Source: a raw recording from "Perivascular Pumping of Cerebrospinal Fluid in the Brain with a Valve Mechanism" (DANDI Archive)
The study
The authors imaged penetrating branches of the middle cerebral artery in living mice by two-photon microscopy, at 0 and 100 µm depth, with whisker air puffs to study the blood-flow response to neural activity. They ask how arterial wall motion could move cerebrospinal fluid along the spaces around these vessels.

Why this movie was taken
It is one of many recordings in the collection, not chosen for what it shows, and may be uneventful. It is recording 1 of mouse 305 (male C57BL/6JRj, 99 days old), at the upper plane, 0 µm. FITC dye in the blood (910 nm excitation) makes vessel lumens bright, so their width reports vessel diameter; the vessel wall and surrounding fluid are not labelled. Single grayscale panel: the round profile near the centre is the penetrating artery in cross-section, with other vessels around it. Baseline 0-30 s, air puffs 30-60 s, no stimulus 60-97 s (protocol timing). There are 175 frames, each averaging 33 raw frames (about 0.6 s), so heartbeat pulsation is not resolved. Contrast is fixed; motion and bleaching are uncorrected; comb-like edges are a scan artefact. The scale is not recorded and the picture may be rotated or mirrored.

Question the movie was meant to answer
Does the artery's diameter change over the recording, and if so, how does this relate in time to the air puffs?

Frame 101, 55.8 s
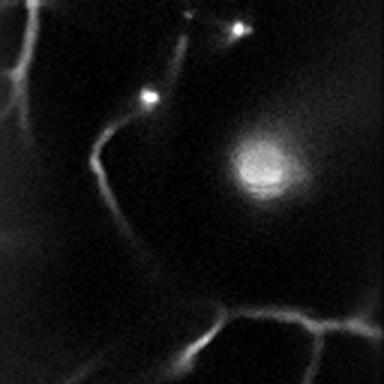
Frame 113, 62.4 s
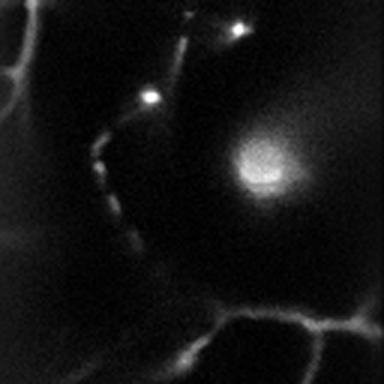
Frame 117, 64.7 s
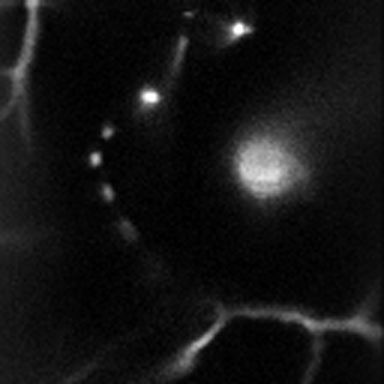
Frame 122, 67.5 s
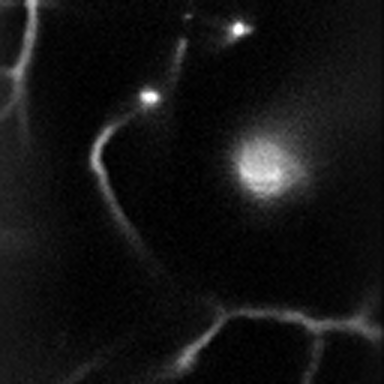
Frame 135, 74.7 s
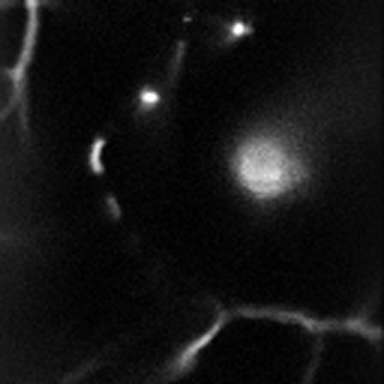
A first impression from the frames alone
A stalled red-cell train backs up, reverses toward the bright spot, then is released within one frame. Seen: four plasma pockets at 62.4 s sit slightly farther from the bright spot at 63.6 s, then all lie closer to it at 64.7 s in the same order with similar spacing, and a continuous column is back at 66.3 s. The spot and neighbouring vessels do not move with them. Inference: the pressure difference along this segment falls close to zero and briefly changes sign, so it may be a cross-connection between two feeds, or a plug may be moving in a connected vessel. Capillary flow reversals are known in cortical networks, but capturing one inside a stall just before release gives a clue to the mechanism.

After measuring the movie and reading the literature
Stalled capillary blood cells shuttle both ways
In one brain capillary of one mouse, a stuck line of red blood cells edged one way and then moved back past its starting point before flow resumed, a two-way shift seen clearly in 2 of 8 pauses in flow there; its cause was not measured.

Capillary red cells normally pass so fast that a 0.6 s average shows an even bright tube. When flow stops, plasma between the cells stands out as bright pockets. The bent capillary does this from 62.4 to 65.8 s.

What could not be tested comes first. Pressure, the vessel's two ends, the raw frames and the flow direction around the event are unavailable, so the cause is inference.

A straightened space-time picture confirms what the first reader saw. Two pockets followed through frames 113-119 moved 4-5 px away from the bright spot, then 18-22 px toward it, while nearby structures stayed within about a pixel. The first step is only about 1.5 native pixels, but several pockets make it together. Because the pockets are evenly spaced, comparing first and last positions even favours a shift the other way (r 0.94 against 0.85). The blur of frame 116 decides: it fits the preceding train swept toward the spot (residual 0.22), not away (0.75) or by a jump (0.80). The pockets were very probably carried, not replaced. The train then crept for about 1.7 s and flow resumed between frames 119 and 120.

The reader called the motion toward the spot the reversal. The usual direction is not visible; weak evidence makes toward the usual one, so the small first step may be the backward one.

A second recording of the same capillary supports two-way motion. Plasma segments travel away from the spot in frames 5-8 and toward it later, after which the vessel stalls for the last 45 s. In that stall the train steps away for about 6 s and returns without release. Shuttling is therefore not a reliable sign of imminent release. In all, 2 of 8 multi-frame stalls show a clear two-way shift, 3 are marginal and the others show none. All are from one vessel in one mouse.

A segment with a small pressure difference that changes sign fits best (about 50%). A moving plug in a connected vessel is the main rival (about 35%). Compression or axial motion remains possible (about 11%): lateral shift was about 0.4 px different during the recording 3 step, too small to explain 14 px directly, but axial motion was not measured. Six of eight stalls without a clear shift, mixed drifts and an indecisive release direction all weaken the pressure reading.

Stalling and occasional direction reversal are already listed for rat cortical capillaries in a review I opened; the 1998 original was not opened. Repeated stalling of particular capillaries is also known. What may be left as new is seeing one identified train shift both ways inside a stall. The source paper could not be read.

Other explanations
(a) A plug (leukocyte, stiff red cell or aggregate) in this or a connected vessel, shifting and then dislodging: about 35%. For: repeated stalls, abrupt release, long dark stretch at the bend in recording 3, other vessels of recording 3 also with stationary gaps. Against: no plug is labelled, and one plug does not readily explain travel of many cells in both directions, although a plug elsewhere in a loop could. It can also act together with the main explanation. 
(b) Mechanical compression or animal movement displacing blood: about 11%. Against: small field shifts; in recording 3 train position did not follow lateral motion outside the step (r -0.01) and weakly inside it (r 0.23). Not clean: mean lateral shift did differ during the step (-0.71 px against -0.32 before and -0.39 after), and r with vertical shift was 0.31 outside it. The difference is about 0.4 px against a 14 px step, but axial motion was not measured. 
(c) Replacement by new pockets or aliasing: about 3%; frame-116 blur argues against it. 
(d) Registration drift, repeated frames, saturation: about 1%.

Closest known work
NEAREST OPENED: PMC13334891 (passages opened), a review whose table credits Kleinfeld et al. 1998 with 'Irregular RBC flow including stalling and occasional direction reversal' in rat recordings of 128 s. Same: stalls and reversals in cortical capillaries. Left as new: one identified cell train shifting both ways inside a single stall in a mouse, 2 of 8 stalls. Kleinfeld 1998 itself (PMC28114) was not opened (I tried PMC28113 in error) and may already show this. 
PMC10495839 (passages opened): a subset of mouse capillaries stalls repeatedly, as here; my search words returned no reversal. PMC12340613 (passages opened): stalls and oxygen; no reversal returned. PMC6750893 (passages opened): simulations in which red-cell distribution makes flow fluctuate; no reversal found. PMC5347440 (passages opened): no reversal found.

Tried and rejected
Rejected or weakened: tissue motion (with the caveats under rival b); new pockets or a +18 px alias; artery dilation (none measured); a steady drift direction in all stalls (mixed); similar trains in the main movie's other capillaries (none). Ten literature searches over titles and abstracts of the open collection found no paper on a shuttle inside a stall. 
Could not be run: raw 17 ms frames, a z-stack, axial motion, direction before and after each stall. A link to the puffs is not testable from one event at 62-66 s; stalls fall before puffs (main frame 28), during (recording 3 frames 63-65, 71-79) and after. 
AVERAGING: each frame is a mean of 33 raw frames from one plane. Averaging cannot create an ordered train that moves consistently, but it hides fast or back-and-forth motion within 0.6 s, so paths between frames are inferred from blur. Enlargement by 3 makes the first 4-5 px step only about 1.5 native pixels; it rests on several pockets moving together. The 25 raw frames left out at the end do not matter.

